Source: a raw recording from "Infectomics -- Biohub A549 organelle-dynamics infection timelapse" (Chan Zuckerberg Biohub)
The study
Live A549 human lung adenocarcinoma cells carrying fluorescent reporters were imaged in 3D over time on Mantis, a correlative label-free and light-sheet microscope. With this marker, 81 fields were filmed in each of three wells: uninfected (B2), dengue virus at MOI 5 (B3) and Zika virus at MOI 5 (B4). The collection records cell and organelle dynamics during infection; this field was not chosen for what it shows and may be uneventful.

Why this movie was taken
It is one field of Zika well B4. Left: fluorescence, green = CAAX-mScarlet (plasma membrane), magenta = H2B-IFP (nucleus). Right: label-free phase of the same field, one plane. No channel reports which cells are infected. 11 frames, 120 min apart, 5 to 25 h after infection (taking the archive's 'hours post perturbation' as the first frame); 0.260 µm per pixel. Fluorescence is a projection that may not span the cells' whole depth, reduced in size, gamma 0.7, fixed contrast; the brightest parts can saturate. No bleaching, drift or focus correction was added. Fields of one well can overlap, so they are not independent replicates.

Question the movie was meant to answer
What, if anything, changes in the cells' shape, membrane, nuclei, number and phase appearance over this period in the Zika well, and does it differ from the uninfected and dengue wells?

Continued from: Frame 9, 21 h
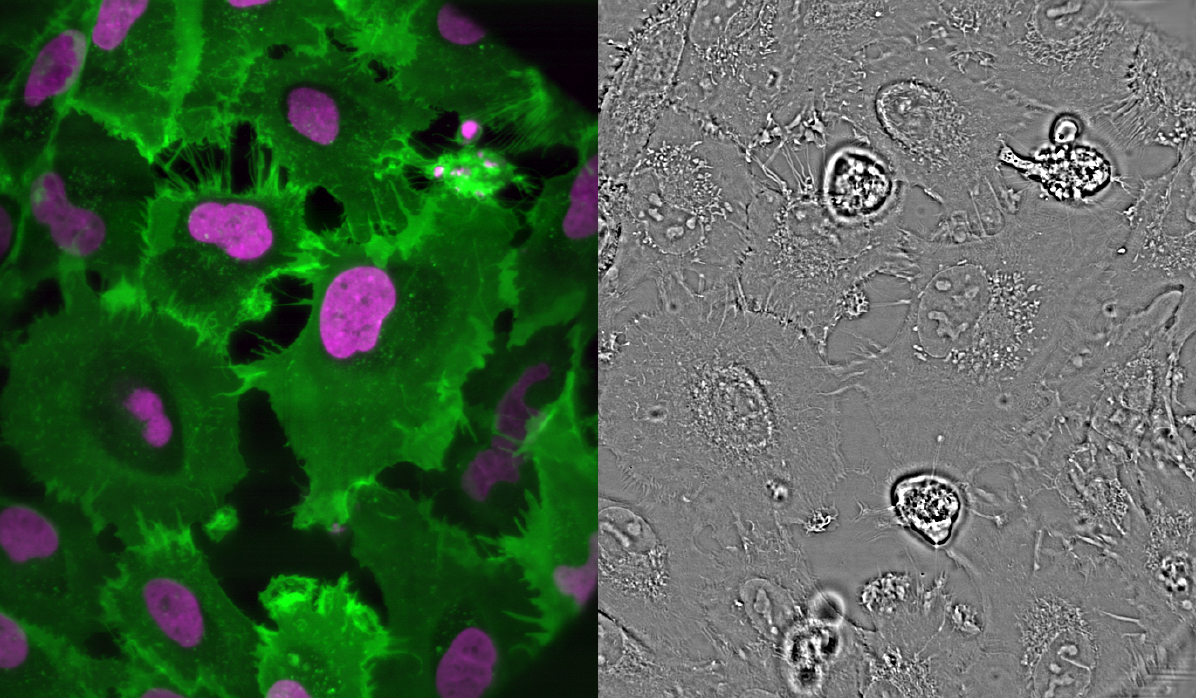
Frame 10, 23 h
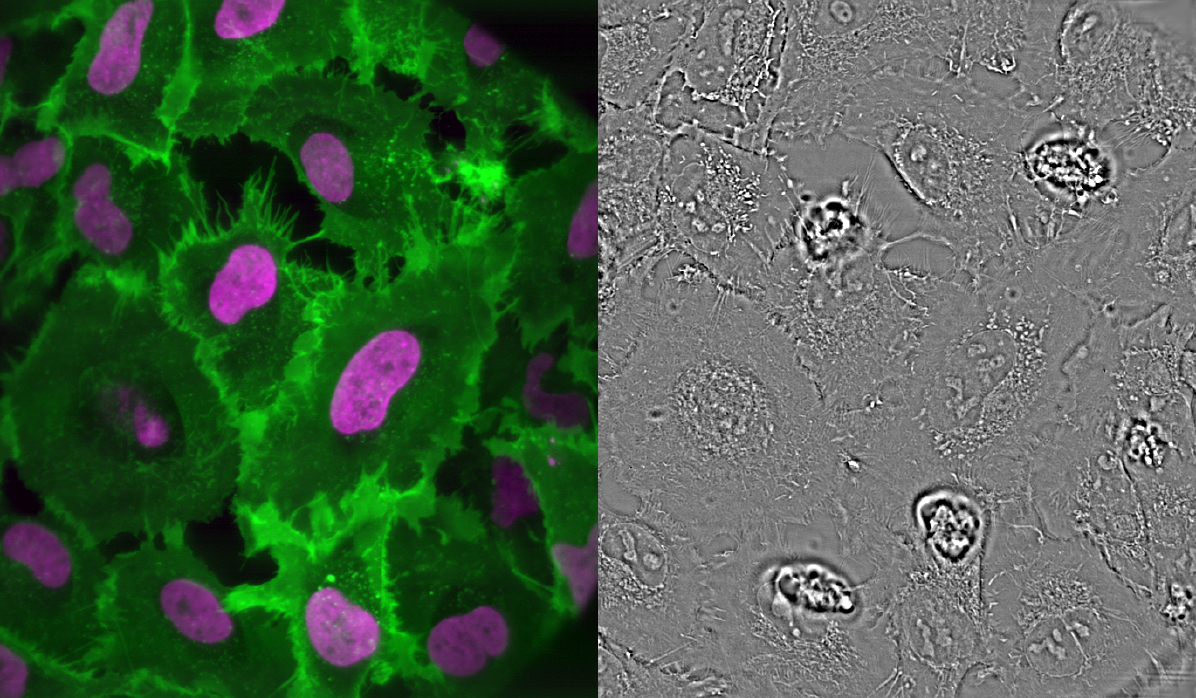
The surviving cells are filling the space left by the dead, and no fifth death is clear. The notched-nucleus cell has stretched its nucleus into a kidney shape and now meets the bright-nucleus cell along a CAAX-rich, toothed border, where membranes probably ruffle or overlap. From below, the formerly ruffled cell has advanced with its nucleus to join them, closing much of the open substrate. The bright-nucleus cell trails longer retraction fibres as the gap above it widens, and its indentation has eased. The tall cell's remains have lost most of their H2B. Dead bodies now rest on or between living cells: the one from the lower margin over a spread cell, the second victim's over the bright-nucleus cell, and a small dense cluster with H2B specks between the two dim-nucleus cells, perhaps debris of the first victim.

In the big spread cell at left, the nucleus has faded further in H2B to one bright lump, but a faint full-sized oval still surrounds it. The nucleus therefore probably persists, mostly out of the imaged depth, while a round granular zone now covers its outline in phase. Organelles or viral replication membranes gathering beside the nucleus could push it aside. Its sheet remains fully spread without blebs, unlike the dead cells at collapse.

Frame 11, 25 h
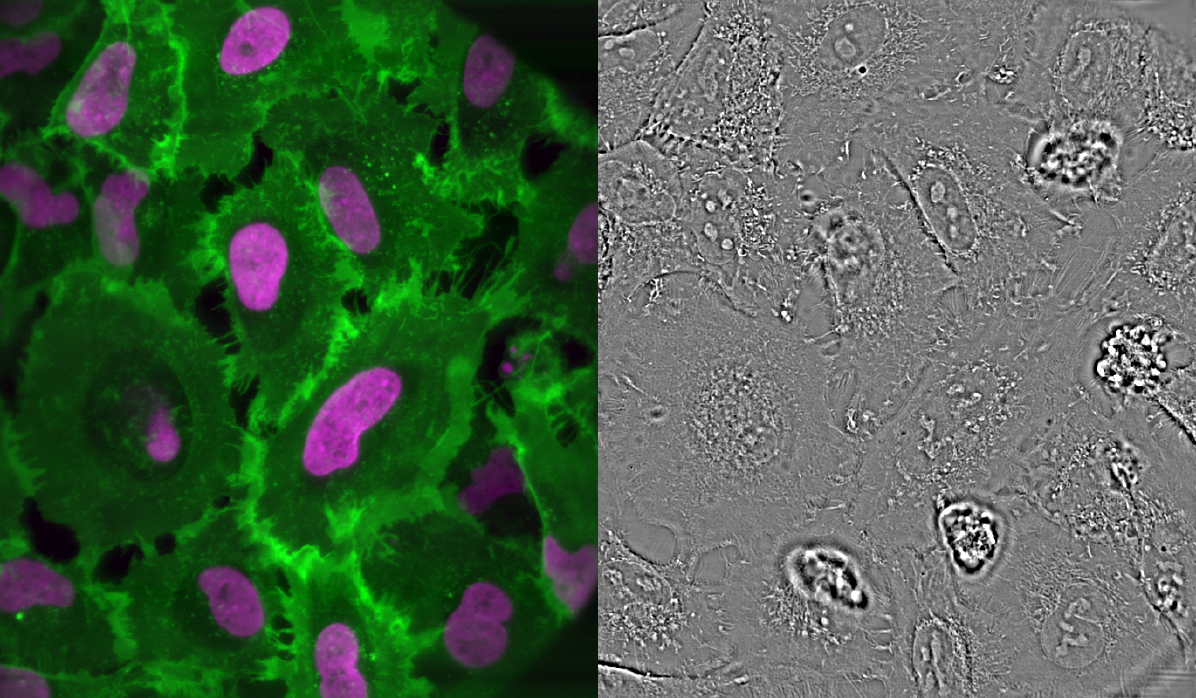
A fifth cell has died: the deeply curved, dim-nucleus cell at the right edge of the field, most likely by apoptosis. In its place lies a phase-dense cluster of blebs holding a few condensed H2B specks. Its dim partner still has an irregular, unfragmented nucleus. The tall cell also passed through a horseshoe nucleus before dying, so persistent curvature may mark cells under stress, but the second victim's nucleus was smooth two hours before it was seen dead.

The big spread cell at left has not worsened: its H2B lump is slightly larger, the faint oval beside it persists, and the CAAX-poor zone is no wider than in earlier frames. A nucleus held partly out of the imaged depth by crowded perinuclear organelles explains this better than chromatin loss; viral membranes could be among them, but nothing here labels them.

The bright-nucleus cell and its upper neighbour have nearly closed the gap that was widening at 23 h, from about 450 to 100 µm². The second victim's body, lying over the bright-nucleus cell, has lost much of its phase contrast, perhaps by breakdown, uptake or moving out of the phase plane. The notched-nucleus cell, its notch deeper, shows retraction fibres along its upper right edge. Five deaths since 15 h, plus a dead body that entered from below, fit Zika killing, but only comparison with the control wells can test that.

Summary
The A549 cells behave as a motile epithelial layer: they extend sheets, exchange contacts and occupy free substrate. Between 5 and 13 h they closed the central gap, with CAAX-mScarlet brightest at borders where membrane probably ruffled or overlapped. Several bent or lobed nuclei became smooth again within hours, so early deformation was probably mechanical.

From 15 h, cells began to die: clear deaths appear at 15, 17, 19, 21 and 25 h, and a further dead body entered from the lower margin at 19 h. A small blebbed body at the left margin at 13 h is uncertain. Blebbing, collapse into phase-dense clusters and H2B clumping indicate apoptosis, and radiating retraction fibres at some sites show that cell bodies contracted while adhesions held. Surviving neighbours spread into the vacated space, so the layer remained mostly covered at 25 h.

A few late nuclear deformations persisted. From 21 h, the large spread cell at left lost most of its H2B signal but kept a faint full-sized nuclear oval and a spread sheet. No mitosis was caught. The two dim nuclei seen at 17 h carry together about the H2B of the one nucleus there at 13 h, so one division probably fell between frames.

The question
Within the field, cells change from migration and spreading at 5–13 h to continuing migration with repeated death from 15 h. Phase gains dense, blebbed remains, and some nuclei become strongly curved or lobed. The number of intact nuclei shows no obvious net fall, because cells enter, leave and possibly divide. No universal vacuolation or membrane change appears.

The comparison can be made only for a few fields. In three uninfected fields, one cell clearly fragmented, at 25 h; one dense body was present from 19 h, and rounded, blebbed cells at 7 and 11 h were less certain. A second Zika field and one dengue field each gained several dense, blebbed bodies, mostly at 23–25 h. Clustered late death is therefore commoner in the infected fields examined and earlier in this one, but it is not specific to Zika. Mitoses were caught in two uninfected fields and the dengue field. Curved or lobed nuclei and CAAX-poor perinuclear zones also occur without virus, and median H2B brightness falls by roughly half in every field, probably by bleaching. With one well per condition, none of this is a statistical test. In other work, wild-type A549 cells infected with Zika at low dose resisted apoptosis for six days (PMC7349056), so early killing here would depend on dose and strain, and light stress remains possible.

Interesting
First, the nucleus of the large left cell largely leaves the H2B image while the cell stays spread (21–25 h). Its signal fell by about 60% in 2 h, yet a faint full-sized oval remained, so displacement out of the imaged depth is likelier than chromatin loss (moderate confidence). What moved it is unknown. In A549 cells, Zika replication vesicles gather on one side of the nucleus by 24 h (PMC13288479), but an uninfected cell also showed a blurred bite in its nucleus at 23–25 h, with granules crowded there. The full 3D stack, then lamin and viral NS3 or dsRNA staining, would test this.

Second, strongly curved nuclei preceded the fourth and fifth deaths, perhaps marking stressed or infected cells. Confidence is low: the second victim's nucleus was smooth, notched-nucleus cells survived, and uninfected cells with lobed nuclei lived on. Tracking curvature against later death across all three wells, treating wells rather than fields as replicates, would test its predictive value.

Third, several dead bodies, including the one that entered at 19 h, remain dense in phase but have little H2B or CAAX-mScarlet signal. Reporter degradation or leakage is possible, but so is rounding above the projected depth. Confidence is moderate in the mismatch, low in its cause. Full-depth fluorescence with caspase and membrane-permeability dyes would separate these.

